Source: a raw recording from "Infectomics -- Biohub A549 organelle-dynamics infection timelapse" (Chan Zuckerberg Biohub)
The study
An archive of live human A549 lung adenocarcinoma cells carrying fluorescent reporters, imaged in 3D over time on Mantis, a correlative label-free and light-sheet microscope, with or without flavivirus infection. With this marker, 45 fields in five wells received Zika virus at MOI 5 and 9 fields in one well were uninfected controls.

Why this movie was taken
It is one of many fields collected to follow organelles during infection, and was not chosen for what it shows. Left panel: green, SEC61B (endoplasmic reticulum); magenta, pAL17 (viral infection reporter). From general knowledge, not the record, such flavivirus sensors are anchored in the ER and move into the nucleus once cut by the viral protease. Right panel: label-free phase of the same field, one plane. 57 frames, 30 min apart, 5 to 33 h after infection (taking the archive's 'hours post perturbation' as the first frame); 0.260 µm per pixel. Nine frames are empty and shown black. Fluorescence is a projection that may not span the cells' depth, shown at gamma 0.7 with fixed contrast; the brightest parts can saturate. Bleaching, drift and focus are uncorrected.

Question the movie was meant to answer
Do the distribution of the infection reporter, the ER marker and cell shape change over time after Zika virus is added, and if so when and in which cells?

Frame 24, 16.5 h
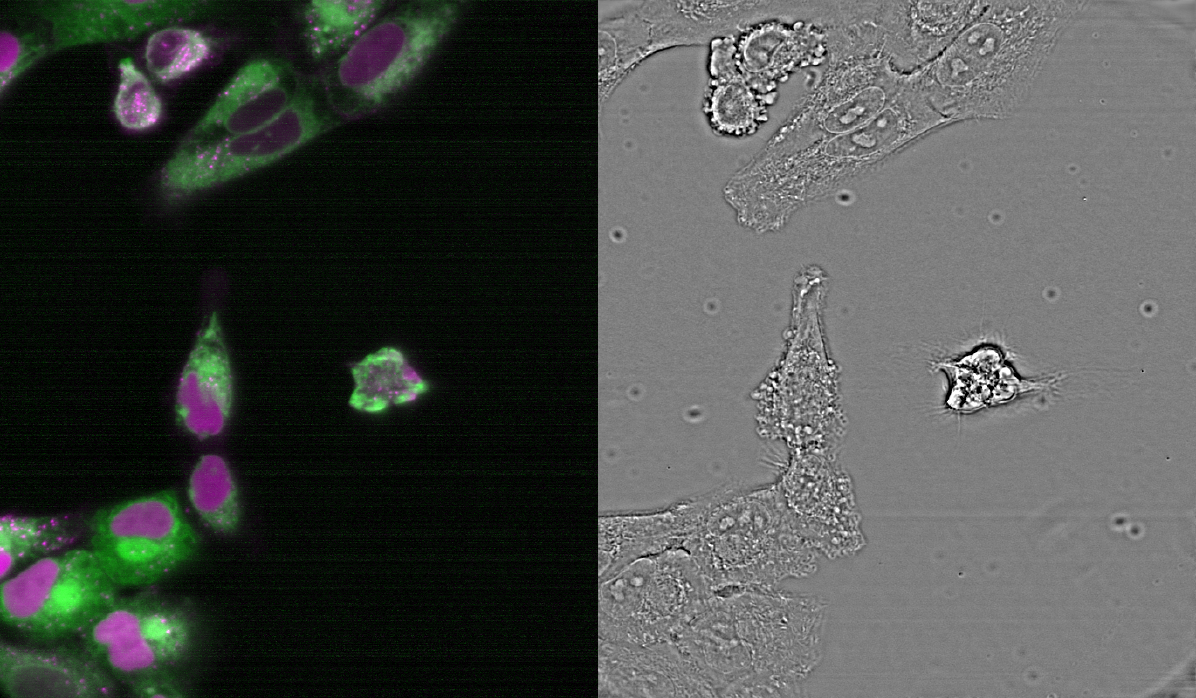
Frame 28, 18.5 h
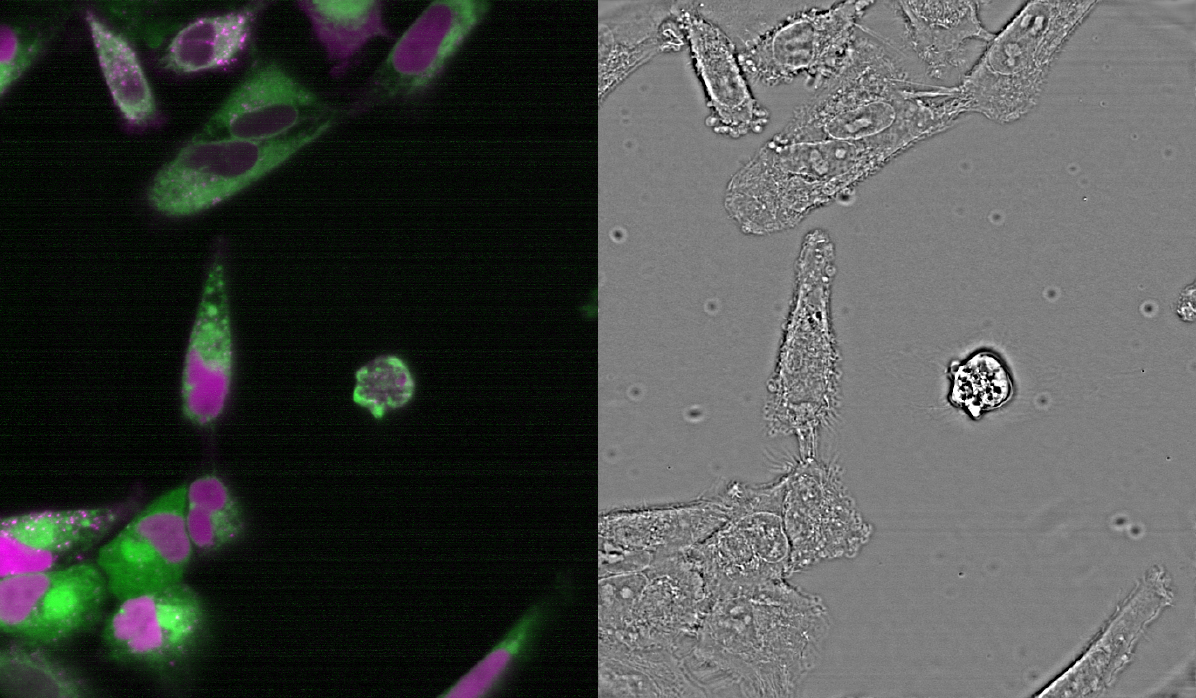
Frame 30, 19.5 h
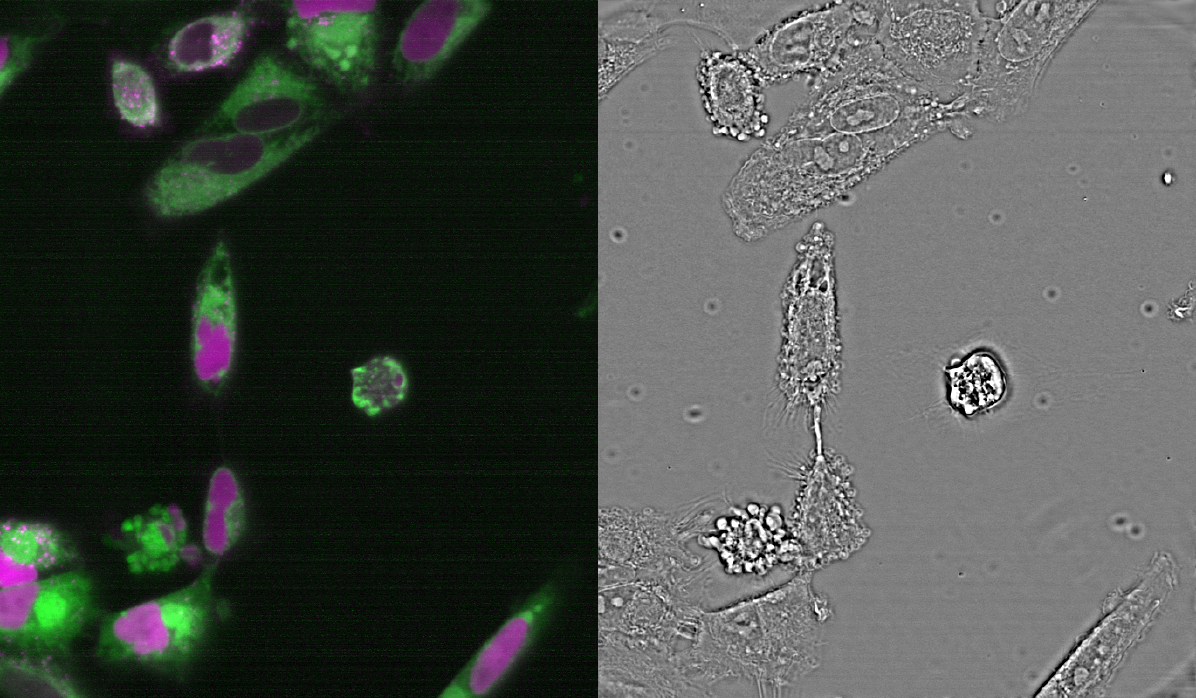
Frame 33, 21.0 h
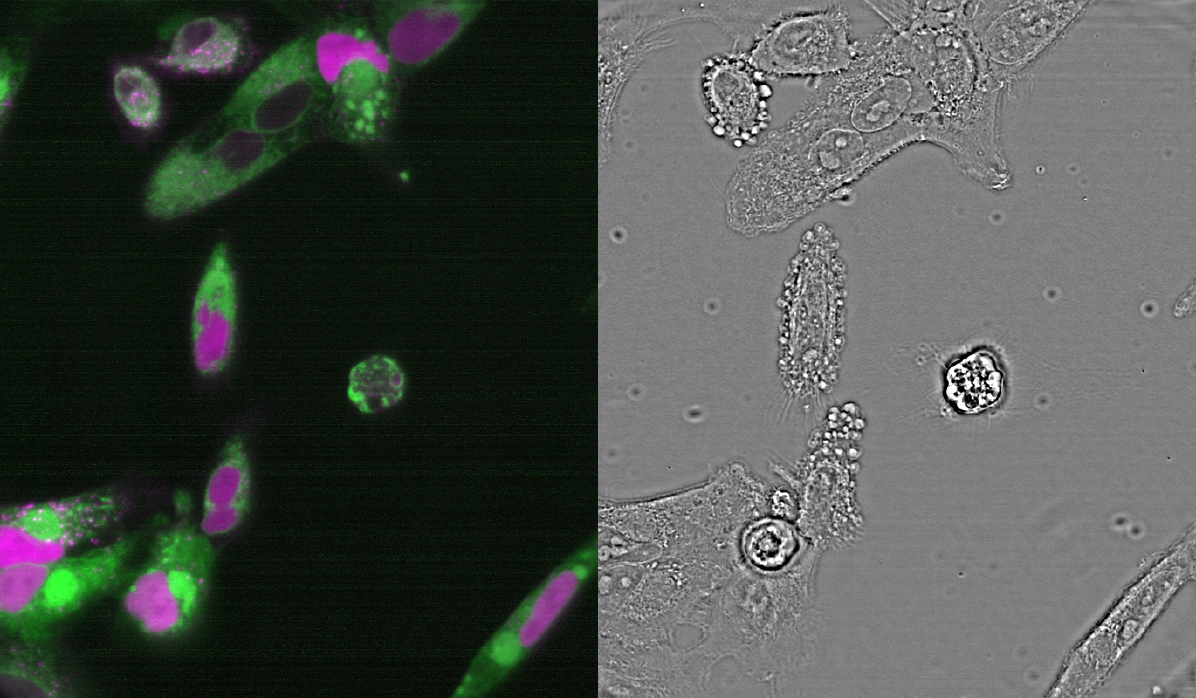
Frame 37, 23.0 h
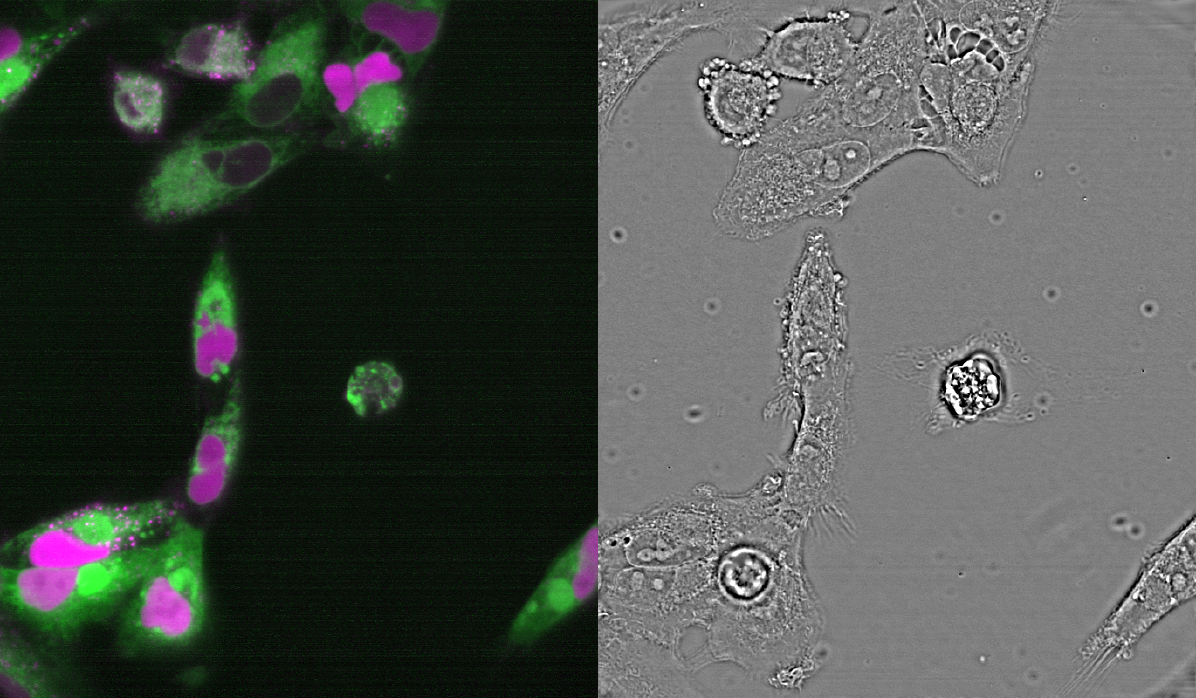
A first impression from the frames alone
Sisters inherit unequal ER and then have different fates. Seen: at 16.0-16.5 h the upper daughter keeps the long process and a large SEC61B-filled cytoplasm, while the lower daughter is small with only a thin ER crescent beside its nucleus. Both nuclei refill with sensor together. The upper daughter then regains ER beads, forms a ring-like ER mass and collapses at 25.0-25.5 h. The lower one keeps a sensor-filled nucleus and is still present, though blebbing, at 33 h. Because both come from one sensor-relocated mother, infection age is matched. Inference: the amount of ER, or of replication compartments and viral RNA in it, received at division may set time to death. Established: ER and viral load need not be partitioned equally at division. This is one pair, so chance is a strong alternative.

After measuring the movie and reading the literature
Infected sister cells: unequal ER, unequal death times
A Zika-infected cell divided into a sister with more endoplasmic reticulum that died 9 hours later and a smaller sister that lived on; in 5 of 6 sister pairs where one died first it was the richer one, which chance could give and which cannot be separated from cell size.

The tests that would decide the claim could not be run: 3D integrated SEC61B and cell volume, a viral RNA readout, blind scoring over all 45 infected fields, and sister deaths in controls. The one test available, death order over more pairs, was not significant.

Seen. A cell whose sensor was already nuclear divides at about 16 h; the daughters are joined by a neck, later a thread, and both nuclei refill within 30 min. The upper daughter has more SEC61B in 14 of 14 measured frames: 1.9-fold at first, 3.1-fold soon after, 1.7-fold by 22.5 h. It is also larger, with 1.6-1.85 times the total sensor at first. It builds a ring-like ER mass, retracts at 25.0 h and is a blebbed remnant at 25.5 h. The lower daughter, though blebbing and later with its own ER mass, is still there at 33 h. So the observation stands, but more than half of the peak excess appears after the first post-division frame, and summed signal rises by a third in that hour. The single projection could therefore exaggerate the ratio, though it would not by itself explain the differing outlines in phase.

Does ER share set time to death? In four other infected movies I measured eleven sister pairs; in five, one sister visibly died first. With the main pair, the SEC61B-rich sister died first in 5 of 6 (one identity inferred; 4 of 5 without it), and in one B2 pair the poorer died first by about an hour. P is 0.22 and 0.38. In 6 of 6 the rich sister also had more total sensor, so ER and cell content cannot be separated. One supporting pair (B2Pa) was near-equal at its first frame, 0.95.

An unplanned comparison: infected pairs had a median ratio of 1.93 (10 pairs) against 1.24 in controls (8 pairs), P=0.0016. Against it: the controls are one crowded field, masks were not blind, frames were chosen, two later infected pairs were only 1.39 and 1.47, total sensor differs less (P=0.08), and early ratios can flip (A3P8). It is a lead.

My reading (inference, about 65%): uneven cytokinesis gives sisters of different size and ER content, and death time varies mostly for other reasons. Inherited ER or viral load has about 15%, size or position about 15%.

The record says nothing on this. The nearest paper I opened times Zika reporter relocation to apoptosis in A549 cells, with no sister analysis in the passages read; A549 sisters under a toxin have been compared for mode of death. New here is only the infected sister pair seen with an ER marker.

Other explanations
1) ER or viral load received at division sets time to death: for, 5 of 6 pairs in the predicted direction; against, P=0.22 (4 of 5 without the inferred pair), collinear with total sensor in 6 of 6, B2Pc opposite, B2Pa near-equal at its first frame; no viral RNA readout, so untested. About 15%.
2) Larger size, spreading or position sets death (upper daughter isolated, lower one touching a cluster): for, the same 5 of 6, since size and ER go together; against, the same B2Pc. Not separable from 1. About 15%.
3) Imaging artefact: projection that misses depth, or mask choice, overstates the inequality: for, summed signal rises 33% in 1 h and A3P8 flips; against, sensor, area and phase outlines also differ in 14 of 14 frames. As the whole explanation about 5%; as a partial contributor likely.
4) Not sisters: excluded for the main pair by the neck at frame 23 and the thread at 26-31.

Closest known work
Nearest, opened: PMC5850402 (passages): A549 cells with a Zika protease-released nuclear reporter, time from relocation to apoptosis per cell; names mitosis only as a future use; no sister analysis in the passages read. Left as new: following the two sisters of a sensor-relocated mother with an ER marker.
PMC6039982 (passages): A549 sisters under a toxin tend to die by similar modality; sister-pair deaths, no virus, no ER.
PMC4274116 (passages): mass asymmetry between sisters in cultured lines; cites a moderately high 8-10% average and says little is known on daughter size and fate.
PMC9640912 (passages): ER plus flavivirus reporter, single-cell time-lapse in dengue; nothing on sisters in the passages read.
PMC5180086 (abstract only): Zika causes mitotic abnormalities and death in neural progenitors.
PMC4554919, PMC13337110 (abstracts only): ER partitioning in uninfected cells.

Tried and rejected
Black-level shift as cause (subtracted locally). Misidentified sisters (neck and thread). Equal ER in the main pair (14 of 14 frames unequal). Rule 'ER-rich always dies first' (B2Pc opposite). First telophase frames of A3P8 and B3P1 were discarded because their ratios change or flip by the next frame; that choice raises the B3P1 ratio. For the main pair the test used 3.12, near its peak, not 1.88. The top-left small pair of the main movie was not measured; both seem alive at frame 57. Several crowded B2 and control pairs were not measured. Masks were hand-drawn and not blind.

